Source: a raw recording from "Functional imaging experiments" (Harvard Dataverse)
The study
Two-photon imaging of one mushroom body output neuron type (MBON03, MBON04 or MBON22) per fly in 27 tethered Drosophila, each in five 5-min trials. Flies were single- or group-housed; some were never given a second, freely moving fly (housing inferred from file labels).

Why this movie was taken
It is epoch 5 of 5, alone, 2 h after epoch 3, from a single-housed adult female never given a second fly; epoch 1 is its control. The fly is head-fixed on an air-supported ball, with no timed stimulus; walking is not shown. Three panels show one single-plane field of MBON04 neurites: top, GCaMP6s (green, calcium); middle, GCaMP6s dF/F, black (0 or less) through purple and orange to pale yellow (2.5 or more), F0 being each pixel's 20th percentile, dim pixels damped; bottom, tdTomato (magenta, calcium-insensitive structural marker). 0.311 µm/pixel; orientation unknown. 300 frames, 1 s apart, each the mean of 8 raw frames, aligned on tdTomato and smoothed. Focal drift, deformation and bleaching are uncorrected, so changes shared with tdTomato may not be calcium. The authors excluded the first minute over a possible effect of laser-scan onset.

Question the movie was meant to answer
Does calcium in MBON04 neurites change over five minutes in a fly left alone, and if so when and where?

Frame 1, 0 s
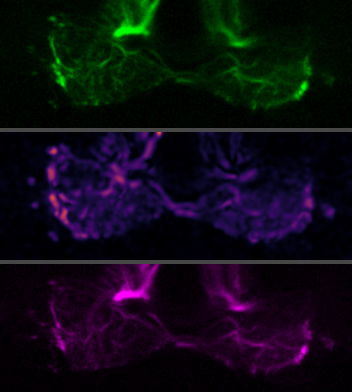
MBON04 is a mushroom body output neuron type that collects Kenyon cell input in the medial lobes, in the β'2mp compartment, and is known from other work to be glutamatergic and to arborise on both sides of the brain. Dopaminergic neurons tune its Kenyon cell synapses, so its output can change with experience and internal state. Here its neurites form two fine, branching arbors linked across the midline by thin processes, with a thick neurite bundle beside each. Which branches are dendritic and which axonal cannot be settled from this plane. Voltage-gated or synaptic calcium entry should brighten GCaMP6s over about a second, while tdTomato reports only how much neurite lies in focus. With no second fly and no timed stimulus, the trial probes spontaneous or self-generated activity.

At the outset, GCaMP6s sits modestly above its low baseline across both arbors and the midline link, most strongly along the outer rim of one arbor and around its branch point below the bundle. tdTomato marks the same branches. This could be elevated calcium, perhaps provoked by scan onset, but early unbleached fluorescence is an alternative, and the patchy, edge-following increases suggest some tissue displacement relative to later frames. One frame cannot separate these.

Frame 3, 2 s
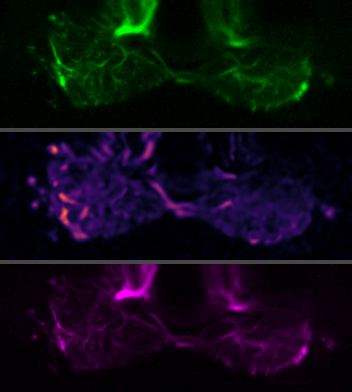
MBON04 shows a small GCaMP6s increase shared by both arbors in these first two seconds, on top of a larger change caused by the brain settling within the focal plane. Between 0 and 1 s the excess at the branch point below the bundle disappears, while short segments along the lower outer rim of that arbor and the midline link become more prominent. tdTomato branches change shape at the same step: the fork below the bundle takes on a different outline. A calcium-insensitive marker should not do that, so different stretches of neurite have probably come into focus. Fly movement or relaxation of the tissue could cause this, but walking is not shown.

Allowing for depth, GCaMP6s relative to tdTomato still rises by several percent through the fine neurites of both arbors, mostly between 0 and 1 s, and stays up at 2 s, when the branch pattern holds. The thick bundles barely change. A shared calcium rise would do this, perhaps provoked by the start of scanning. The branch-point signal, which drops and partly returns without the rest of the arbor, looks more like displacement than local calcium entry.

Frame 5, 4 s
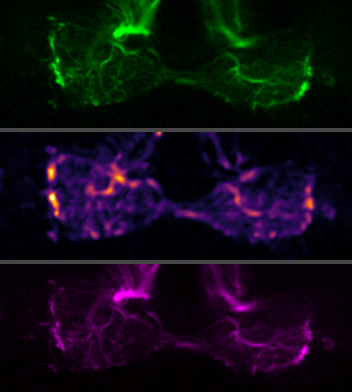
The brain has probably shifted again relative to the imaging plane, so the jump in apparent MBON04 activation is different neurite coming into focus, while the shared elevation of the first seconds simply persists. Between 2 and 3 s, GCaMP6s jumps along the branch below one bundle, the main branch of the opposite arbor and both outer rims. In the same step tdTomato redraws those branches, reveals fine fibres fanning from the bundle, and loses much of the thin midline process. Calcium entry cannot reroute a branch, whereas a fly movement that displaces the brain could.

From 3 to 4 s the anatomy largely holds, and GCaMP6s stays high, strengthening slightly at one outer rim. GCaMP6s relative to tdTomato, compared at matching depth, is about the same in both arbors at 4 s as at 2 s, so no new calcium has to enter to explain the brighter branches. The fine neurites remain mildly elevated on both sides, which would fit shared spontaneous input or an effect of scan onset. The branch-point signal seen at 0 s returns with the plane, which further weakens a local-calcium reading.

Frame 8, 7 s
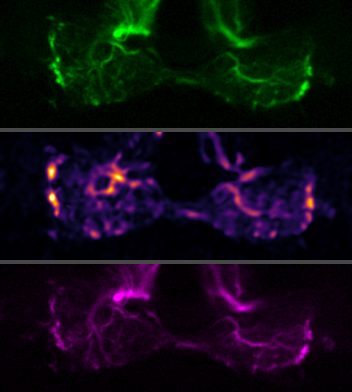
MBON04's fine neurites probably lose part of their small shared GCaMP6s elevation over these three seconds, while the strongest apparent signals remain tied to tissue position. The diffuse haze seen at 4 s fades gradually through both arbors, and the midline link weakens with it. tdTomato shows no comparable loss: fine fibres remain visible and the midline process stays in view. Relative to tdTomato, GCaMP6s falls by about 6% in both arbors while the thick bundles hardly change, which makes bleaching alone a poor explanation. A fall over seconds would suit calcium being cleared and slow GCaMP6s decay after the brief rise at 1 to 2 s, although recovery from scan onset would look the same. A subtle focus change could still contribute.

The outer rims and the branches below the bundle do not share this decay. Beside the bundle, GCaMP6s instead closes into a ring around a dark centre by 7 s, as tdTomato reveals more of a process curving along the same path. That is more likely neurite moving into focus than calcium spreading around a loop.

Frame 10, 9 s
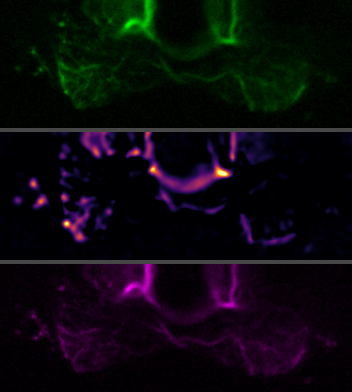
The fly's brain has probably lurched through the focal plane, exposing a different depth of the same MBON04 neurites, so this is not a reliable calcium event. Between 7 and 8 s, GCaMP6s dims along the outer rims and the ring beside the bundle, while tdTomato also loses part of the curved process there and shows more of the fibres approaching the midline. By 9 s the plane is quite different: tdTomato loses the main branches of both arbors and reveals a broad arc joining the two bundles, with a thinner process below it.

The arc fits a commissure carrying neurites between hemispheres, as expected of a bilateral neuron. Its high dF/F probably reflects neurite entering pixels whose baseline was nearly empty, and the arbors' fall to zero need not mean inhibition. So abrupt a shift suggests a body or proboscis movement rather than slow drift, but neither is shown. The slow fade of the shared elevation is a separate process: it was under way while the arbor plane still held, before the lurch.

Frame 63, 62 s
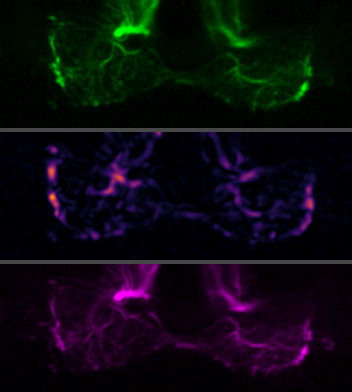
The fly's brain is rocking between two depths in a slow, fairly regular cycle, so MBON04's apparent activity alternates with whichever neurites are in focus. The midline arc plane returns at about 10, 21, 29, 41, 51 and 60 s, and the arbors fill the intervals between. One cycle shows how completely the signal follows position: from 53 to 56 s GCaMP6s climbs along the outer rims and the branches below the bundle as tdTomato reveals more of the curved process beside it, by 58 s both have receded, from 59 to 61 s the arc plane holds, and at 62 s the arbors return within one frame. The lurch at 9 s was therefore one beat of a rhythm.

A repeat every 8 to 12 s fits an internal pump, such as proboscis, gut or heart, better than isolated changes in posture, but none of these is shown. The arc is fainter on some visits in tdTomato as well as GCaMP6s, so excursions differ in depth.

Beneath the rocking, MBON04's early elevation drains away. At matching depth, GCaMP6s relative to tdTomato falls by about another tenth in both arbors, mostly within the first 20 to 30 s, but by only a few percent in the bundles. Recovery from scan onset could explain this.

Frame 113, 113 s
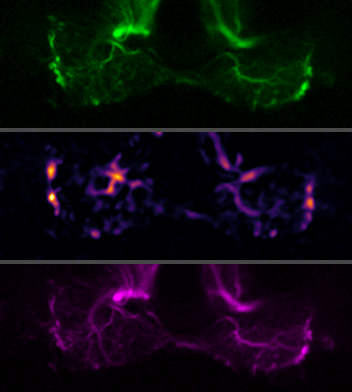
MBON04's calcium appears steady while the brain keeps rocking between two depths, returning so precisely that the arbors show nearly the same GCaMP6s pattern before and after each excursion. Excursions come about every 9 to 10 s, near 69, 80, 89, 98 and 107 s. In the last, the arbors are in view at 104 to 105 s, give way to the arc plane at 106 to 107 s, and are back by 109 s. An elastic return like this fits rhythmic muscle contraction or pressure change better than drift. At matching depth, GCaMP6s relative to tdTomato stays within a few percent in both arbors throughout, so the rhythm itself carries no visible calcium pulse.

Compared with 62 s, the arbor plane has settled slightly differently: tdTomato now shows much more of the curved process beside the bundle, and the GCaMP6s ring follows it. The stronger branch-point signal and the weaker haze in fine neurites therefore need not mean a redistribution of calcium.

The slight brightening of rims and branch point up to 112 s, and the dimming at 113 s, also follow depth: tdTomato moves the same way and the ratio does not rise and fall with them. The dimming comes just as the next excursion falls due.

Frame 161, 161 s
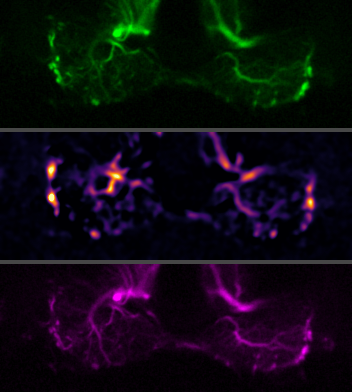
MBON04 has a clear calcium episode in this interval, shared by both arbors, and the brain's rocking pauses while it lasts. The arc plane is visited once more at 114 to 115 s. At 119 to 120 s, GCaMP6s then rises through the fine neurites on both sides, to about 20% above the preceding minutes' level relative to tdTomato at matching depth. It sags to about 8% near 126 s, climbs again to 14 to 19% from 127 to 134 s, and returns close to baseline by about 142 s. The thick bundles rise by only 2 to 6%. So broad a change in neurites whose tdTomato matches quiet frames cannot be put down to focus. It suggests synaptic or spike-driven calcium entry shared across hemispheres.

The next full excursion was due near 124 s, but the brain makes only shallow shifts at about 119 and 127 s and otherwise holds the arbor plane until about 144 s, after which excursions resume near 145 and 157 s. The calcium rise begins before the missed beat. A change in arousal or posture could drive both, but behaviour is not shown.

The bright branches at 152 to 154 s and their dimming at 155 s mostly follow depth. By 161 s MBON04 is near its earlier level, so the episode did not last.

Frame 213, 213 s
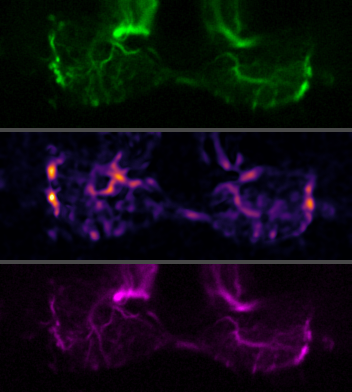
MBON04 enters a second calcium episode at the end of this interval, again through the fine neurites of both arbors, while its larger branches still follow tissue position. Before that the rocking has settled into a steady beat, with excursions near 166, 174, 183, 193 and 202 s, and GCaMP6s relative to tdTomato stays close to baseline. At 206 s the ring and branch point are bright only because the curved process is in focus. By 208 s GCaMP6s has jumped in the fine neurites, and it stays 14 to 23% above quiet frames of the same depth through 213 s, with the midline link up by about 15%. The thick bundles rise by only 2 to 6%, and tdTomato shows no comparable gain.

At 213 s the rims, ring and branch point drop as tdTomato loses much of the curved process, but the fine-neurite elevation remains. This separation argues against one focus shift dimming or brightening everything together. Shared synaptic or spike-driven input could explain it, since the neuron type spans both hemispheres.

The excursion due near 212 s is reduced to this partial shift. As at 119 s, the calcium rise begins before the missed beat, so the two may share a cause, though fly behaviour is not shown.

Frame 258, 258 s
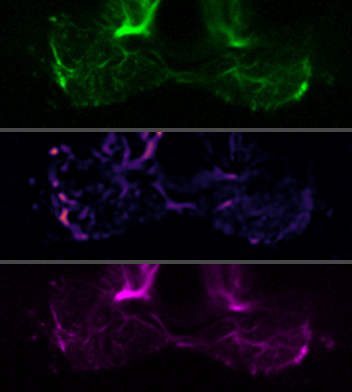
MBON04's second calcium episode ends as the brain settles at a new depth, and further rises follow there. GCaMP6s in the fine neurites falls to within a few percent of baseline by about 216 s, just as tdTomato begins to lose the curved process beside the bundle and reveals fibres fanning from the bundle and paired processes converging on the midline. The lost rim and ring signals are therefore mostly neurite leaving focus. Arc-plane excursions continue from this position, near 221, 233, 247 and 253 s, with smaller shifts between them, more irregularly than before.

From about 228 to 232 s GCaMP6s is again raised by roughly 10% in both arbors and the midline link at matching depth. A stronger rise starts at 254 s, right after the lurch to the arc plane at 253 s. At 249 and 258 s tdTomato matches almost perfectly, yet GCaMP6s relative to tdTomato is about 20% higher in both arbors at 258 s, 17% higher in the midline link, and only 2 to 5% higher in the bundles. Residual displacement cannot easily mimic that.

MBON04 therefore appears to be receiving shared input again. Its start just after a movement would suit motor-related or arousal input, but one coincidence cannot show this.

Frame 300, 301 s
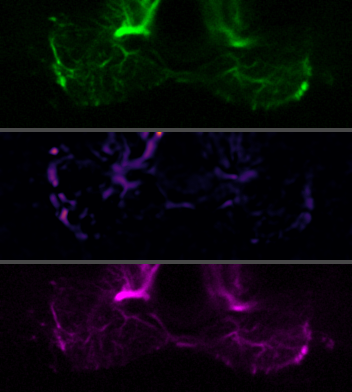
MBON04's third strong calcium episode continues into this interval, fades, and is followed by one brief, weaker rise before the end. GCaMP6s in the fine neurites of both arbors stays about 10 to 18% above quiet frames of the same depth until about 263 s, eases at 265 s, returns to about 18% from 267 to 270 s, and drops by 272 s. A smaller bump follows near 277 s. The bundles rise by only 2 to 3%. From about 262 to 275 s the brain also holds an intermediate depth without a full excursion, another pause that overlaps raised calcium. The excursion near 285 s comes when calcium is low again.

Between 295 and 296 s, GCaMP6s lifts by 12 to 13% relative to tdTomato through the fine neurites on both sides, while tdTomato branches barely change. The haze is still present at 298 s, fades by 299 s and is almost gone at 300 to 301 s. That rise and decay over seconds suits brief input followed by calcium clearance and GCaMP6s decay.

The branch point behaves differently: it is nearly absent at 292 and 294 s, reappears at 295 s, weakens at 298 s and recovers afterwards, so it tracks small depth shifts. The low final signal shows no sustained rise.

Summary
MBON04 carries mushroom body output through arbors in both hemispheres; this type has sparse dendrites and dense axons on both sides (PMC4273437), so much of the fine neurite here may be axonal. Most apparent activity came from the brain moving. It rocked between the arbor plane and a deeper or shallower midline arc about every 9 to 10 s, paused from about 116 to 144 s, resumed, and at about 216 s settled at a new depth with a less regular rhythm. Comparing GCaMP6s with tdTomato at matching depth uncovers real calcium episodes beneath this, shared by both arbors and the midline link: about 119 to 141 s, 208 to 214 s and 254 to 271 s, each 10 to 20% above quiet frames, with weaker rises near 228 to 232 and 296 to 298 s. The bundles changed by only 1 to 6%.

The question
Yes: calcium in MBON04 changes over the five minutes, in episodes of several to about twenty seconds rather than as a lasting shift, and mainly in the fine neurites on both sides at once. From 62 to 113 s and for most of 145 to 206 s it stays within a few percent of baseline. Rim, ring and branch-point signals follow tissue position. The ratio also starts 20 to 30% high and drains over the first 20 to 40 s; epochs 1, 3 and 4 of this fly also start high, which supports an effect of scan onset and the authors' exclusion of the first minute. Epoch 1 spends a similar share of its later time elevated (about a fifth, against a quarter here), so one fly gives no sign that hours alone changed this activity.

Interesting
1. Calcium is high when the rocking weakens. From 60 to 215 s the two are clearly anticorrelated (r about -0.7), both rises in that span begin before the missed beat, and epoch 4 shows the same coupling. Confidence in the coupling is moderate. A shared change in arousal is a guess; activating driver lines that include MBON04 promotes wakefulness (PMC4273436). Ball velocity, leg and proboscis video aligned to the rises would test it.

2. The source of the rhythm is unknown. I am confident of its period. Adult *Drosophila* heart valves permit periodic retrograde flow (PMC11925464), so heartbeat reversal could change head pressure; proboscis or gut contractions are alternatives. Epoch 1 lacks the regular rhythm, so it is not fixed. Imaging the heart, or immobilising the proboscis, could separate these.

3. Both arbors rise together (correlation about 0.85 after the first minute). Common Kenyon cell or dopaminergic input is likely, but each neuron's axons reaching both sides would also do it. Confidence that this is calcium is fairly high. Volumetric imaging with a calcium-insensitive GFP control, then silencing Kenyon cells, would test it.

